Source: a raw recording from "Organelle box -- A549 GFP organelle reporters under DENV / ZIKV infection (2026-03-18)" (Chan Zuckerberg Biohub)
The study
Live A549 human lung adenocarcinoma cells, each well carrying one GFP-tagged organelle marker, were imaged in 3D every 6 h on a spinning-disk confocal in two uninfected wells, one Dengue-infected well and one Zika-infected well. Filming began a few hours after virus was added to the infected wells; no dose is given.

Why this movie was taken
It is one field of uninfected control well B1, one of 18 uninfected fields with this marker, for comparison with 9 Dengue and 9 Zika fields. Nobody chose it for what it shows. Left: GFP-tagged MAP4, a marker for microtubules, as a maximum projection that may not span the whole cell depth, shown with gamma 0.7; the brightest parts can saturate. Right: label-free phase, one plane, reconstructed from brightfield. There are only 4 frames, at 0, 6, 12 and 18 h after the first; 0.353 µm per pixel. Cells can move, divide or detach unseen between frames. Bleaching, drift and focus were not corrected. There is no nuclear or infection channel. Fields of one well may overlap and are not independent replicates.

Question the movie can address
Without virus, what do the MAP4 signal, cell shape, cell number and cell arrangement look like over 18 h, as a baseline for the infected wells?

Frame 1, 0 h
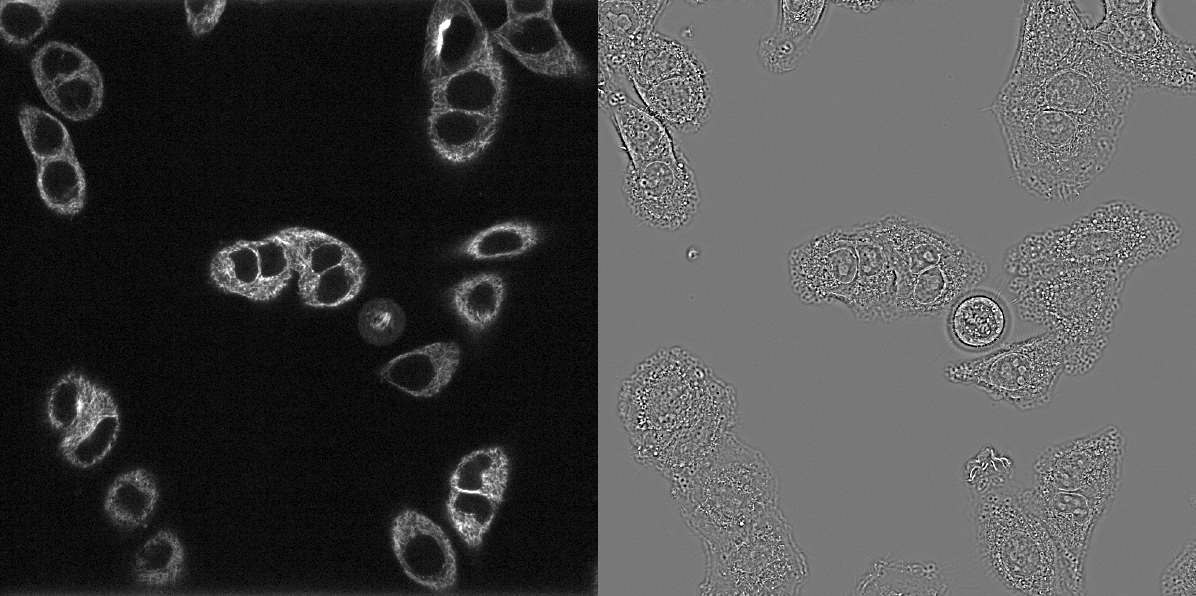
These A549 lung carcinoma cells are in ordinary, unsynchronised growth, mostly in interphase, with at least one dividing. MAP4 binds along the microtubule wall and, from other work, helps stabilise polymer, so its GFP tag reports where microtubules lie. Microtubules carry organelles through the cytoplasm and are rebuilt into a spindle at mitosis. In other cells flaviviruses can rearrange microtubules into cages around their replication sites or the nucleus (PMC10766649), so this uninfected well shows how much the network changes through growth and division alone.

In interphase cells, MAP4 forms a fine mesh enclosing nuclei that stay dark because the protein is excluded from them and the projection probably takes in little of the microtubule layer above or below. Phase shows cells spreading well beyond this mesh; their thin margins probably lie outside the projected depth, so the network's apparent extent is not cell size. One interphase cell at the top of the upper-right island packs MAP4 into a dense bar along its nucleus, probably a thick microtubule bundle rather than a spindle, because the nucleus is intact.

One cell, about 17 µm across, has rounded up and concentrated MAP4 in a compact, fibrous central structure over a dim, diffuse cytoplasm, as expected of a mitotic spindle; its exact stage is unclear. Several nuclei sit in close pairs separated by a thin MAP4-rich strip. They may be recent sisters or binucleate cells, which this marker cannot settle. The cells form small islands with much open substrate, leaving room to spread and proliferate.

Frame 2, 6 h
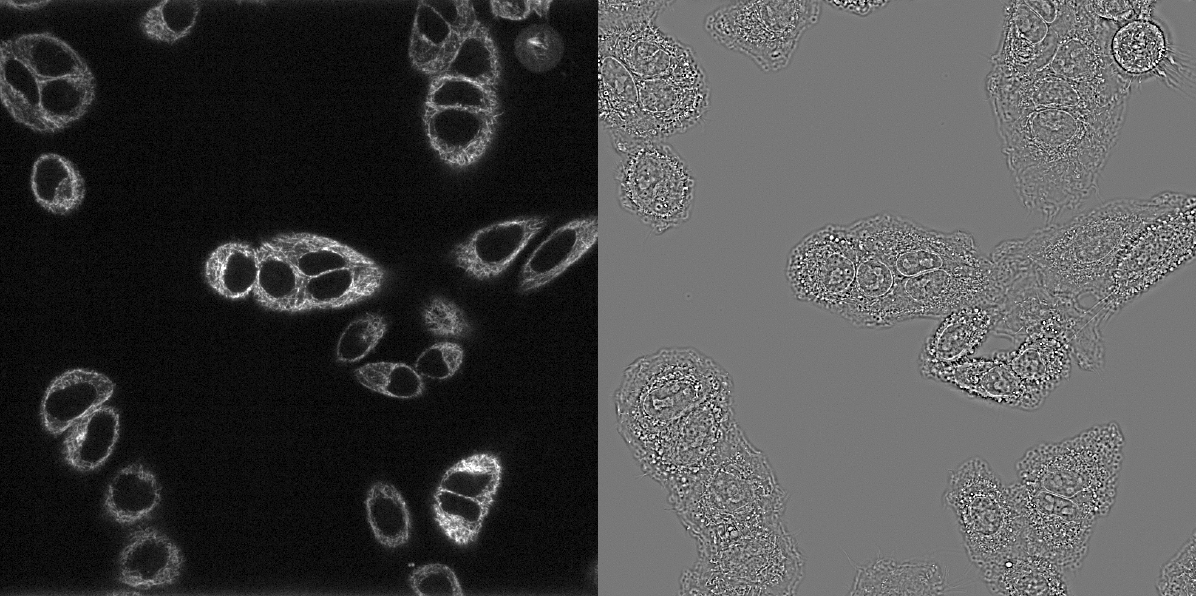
The cell in mitosis has very probably completed division: its rounded form is gone, and where it and one interphase neighbour lay there are now three small, compact cells, the number expected from two daughters plus that neighbour. Which two are sisters is uncertain. Each has rebuilt a MAP4 mesh around a dark nucleus, so the spindle's microtubules have been replaced by an interphase array within 6 h.

Another cell, at the upper right, has rounded up around a bright, spindle-like focus; phase shows thin projections, probably retraction fibres. In other cells these keep a mitotic cell anchored and guide the daughters' respreading (PMC7614879). The island beside it shows one more nucleus, from an unseen division or from a cell moving in from outside the field.

Some paired nuclei now look like separate cells. The left-hand pair's meshes have parted, its upper member probably joining the island above, although phase still shows thin cytoplasm bridging the gap. The lower-left pair has distinct meshes with a gap between. The lower-right pair still shares its thin strip, so binucleation remains possible there. An elongated cell at the right edge probably migrated in. Division and movement alone therefore remodel this network without virus.

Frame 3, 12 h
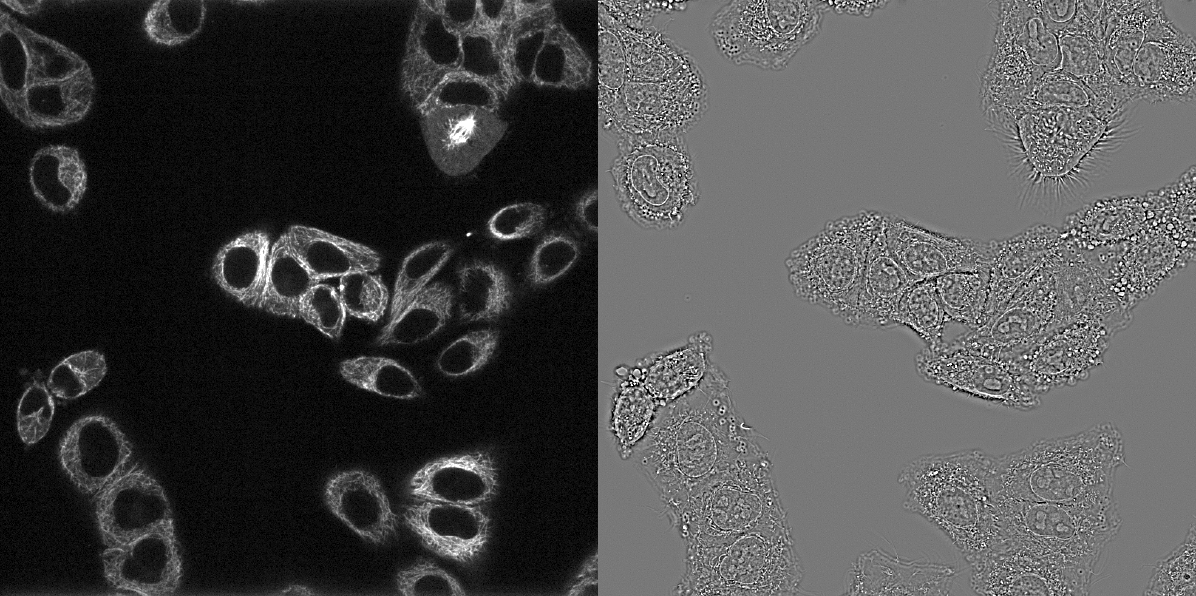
Cell division continues without virus, so the uninfected islands are filling up. A cell at the lower edge of the upper-right island has entered mitosis: MAP4 has left its interphase mesh for a dense spindle in a diffuse cytoplasm. From other work, mitotic phosphorylation weakens MAP4's hold on microtubules (PMC12830715), which may contribute to that haze. Phase shows radiating retraction fibres around this cell. Where the 6 h mitotic cell stood, two interphase cells now lie side by side, probably its daughters.

Another division probably came and went unseen in the lower-left island, which holds one more cell and two small, compact neighbours meeting at a narrow point. The central cluster also holds one more, again with two small neighbours. A MAP4-bright bead between these could be a midbody remnant, which would make them sisters; but one compact cell that lay just below the cluster at 6 h is no longer in its place and may simply have joined. Further right there are about three more cells, one of them entering at the edge, and lineages are too tangled to follow.

The lower-right pair now has two meshes with a gap between, so binucleation there is unlikely. Interphase meshes otherwise persist, with filaments often bundled along cell contacts and tapered ends.

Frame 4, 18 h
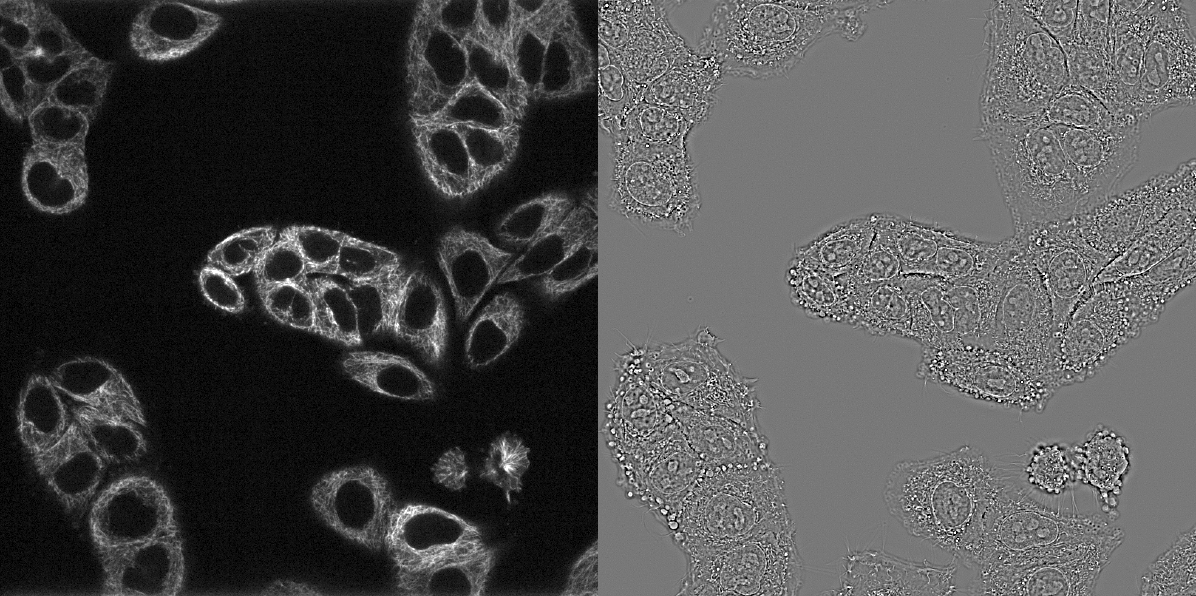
The uninfected cells keep dividing and packing into larger islands. The cell in mitosis at 12 h has almost certainly divided: two flattened cells now share a border in its place, each with a MAP4 mesh around a dark nucleus, and its retraction fibres are gone.

The upper-left island has roughly doubled, from three clearly visible nuclei to six. Its meshes now reach the far-left cell, and a MAP4-bright focus lies among three of its nuclei, perhaps a midbody remnant or a microtubule-organising centre. Division and entry from beyond the field cannot be separated there. The central cluster has gone from five outlined nuclei to about eight. A small pair at its left tip suggests one unseen division, and two other pairs separated only by a thin MAP4 strip may be sisters. The lower-left island has gained a cell, probably from its uppermost large one, while the two compact neighbours have respread.

Above the lower-right group, two small rounded bodies, about 13 and 17 µm across, are joined by a narrow beaded waist in phase. They are probably sisters from a late or just-finished division, and one of the bright 12 h pair, of which one bright cell remains, is probably the parent. MAP4 fibres radiate within each, and thin fibres anchor them. Their unequal sizes, beaded margins and lack of a MAP4-bright bridge leave blebbing or early death possible. Interphase meshes elsewhere remain filamentous, so crowding, rounding and reassembly belong in the virus-free baseline.

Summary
Microtubules organise the cytoplasm in interphase and separate chromosomes in mitosis; MAP4 binds their walls and so reports both arrangements. These uninfected A549 cells repeatedly switched between the two while growing unsynchronised. At 0 h most cells had filamentous meshes around dark nuclei, and one rounded cell held a compact, spindle-like structure. By 6 h that cell had very probably become two interphase daughters, while another cell had rounded up in the upper-right island. At 12 h daughters probably stood in its place, and a third cell showed the clearest spindle, with MAP4 otherwise diffuse. By 18 h two flattened cells with rebuilt meshes occupied that site, two small rounded bodies, probably sisters, had appeared lower right, and the upper-left island and central cluster had gained about three nuclei each. Other divisions probably fell between frames. Proliferation, respreading and some migration enlarged the islands. The far-left cell's mesh stood apart from the upper-left island at 6 and 12 h, although phase shows their margins touching, and the meshes met by 18 h. All three mitotic cells had very probably returned to interphase arrays by the next frame.

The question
Partly answered. All four frames show the baseline interphase state: filamentous MAP4 around dark nuclei in flat, rounded-to-elongated cells. Mitotic rounding or a spindle is seen at 0, 6 and 12 h, so neither feature alone would indicate infection. By approximate count, MAP4-outlined cells rise from about 26 to about 45, including any net migration into the field. Cell cover in phase grows about 1.4-fold while the MAP4-outlined area nearly doubles, so the cells pack more tightly and more of each network enters the projection, through crowding or a focus shift. One more field of this well and one of the other uninfected well show the same trend. No clear death is seen, although the rounded pair at 18 h could be dying, and a crumpled body without MAP4 at 0 h, gone by 6 h, may be debris. Typical mesh brightness stays level, but MAP4 brightness cannot be compared rigorously because of bleaching, focus, projection depth and display saturation. The 6 h gaps give no division rates, and nothing here speaks to infection itself.

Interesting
1. Mitotic cells differ in how far they round up. The 0 h cell is nearly spherical, about 17 µm across, whereas the 12 h cell stays angular, attached to its island and ringed by retraction fibres. Adhesion or mitotic stage could explain this. The difference is clear, its cause unknown. The flatter cell may also show a brighter spindle because more of it lies in the projected depth. Imaging every few minutes with DNA and adhesion markers would separate these.

2. A cell at far left, probably the same one, has MAP4-rich cytoplasm indenting its nucleus at 6, 12 and 18 h; phase shows the same bean-shaped nuclear outline at 12 h. Centrosomal microtubules or the Golgi may press there, or the nucleus may simply be lobed. I am fairly sure of the indentation and unsure of the mechanism. Centrosome, Golgi and lamin markers, with brief nocodazole treatment, would test this.

3. Bead-like bodies gather along some free cell margins in phase, notably at the right edge at 12 h and in the lower-left island at 18 h. They could be lipid droplets, vesicles or blebs; one phase plane cannot tell. Lipid and membrane dyes would help, and matter because dengue depletes lipid-droplet triglycerides through autophagy in other work (PMC3185800).

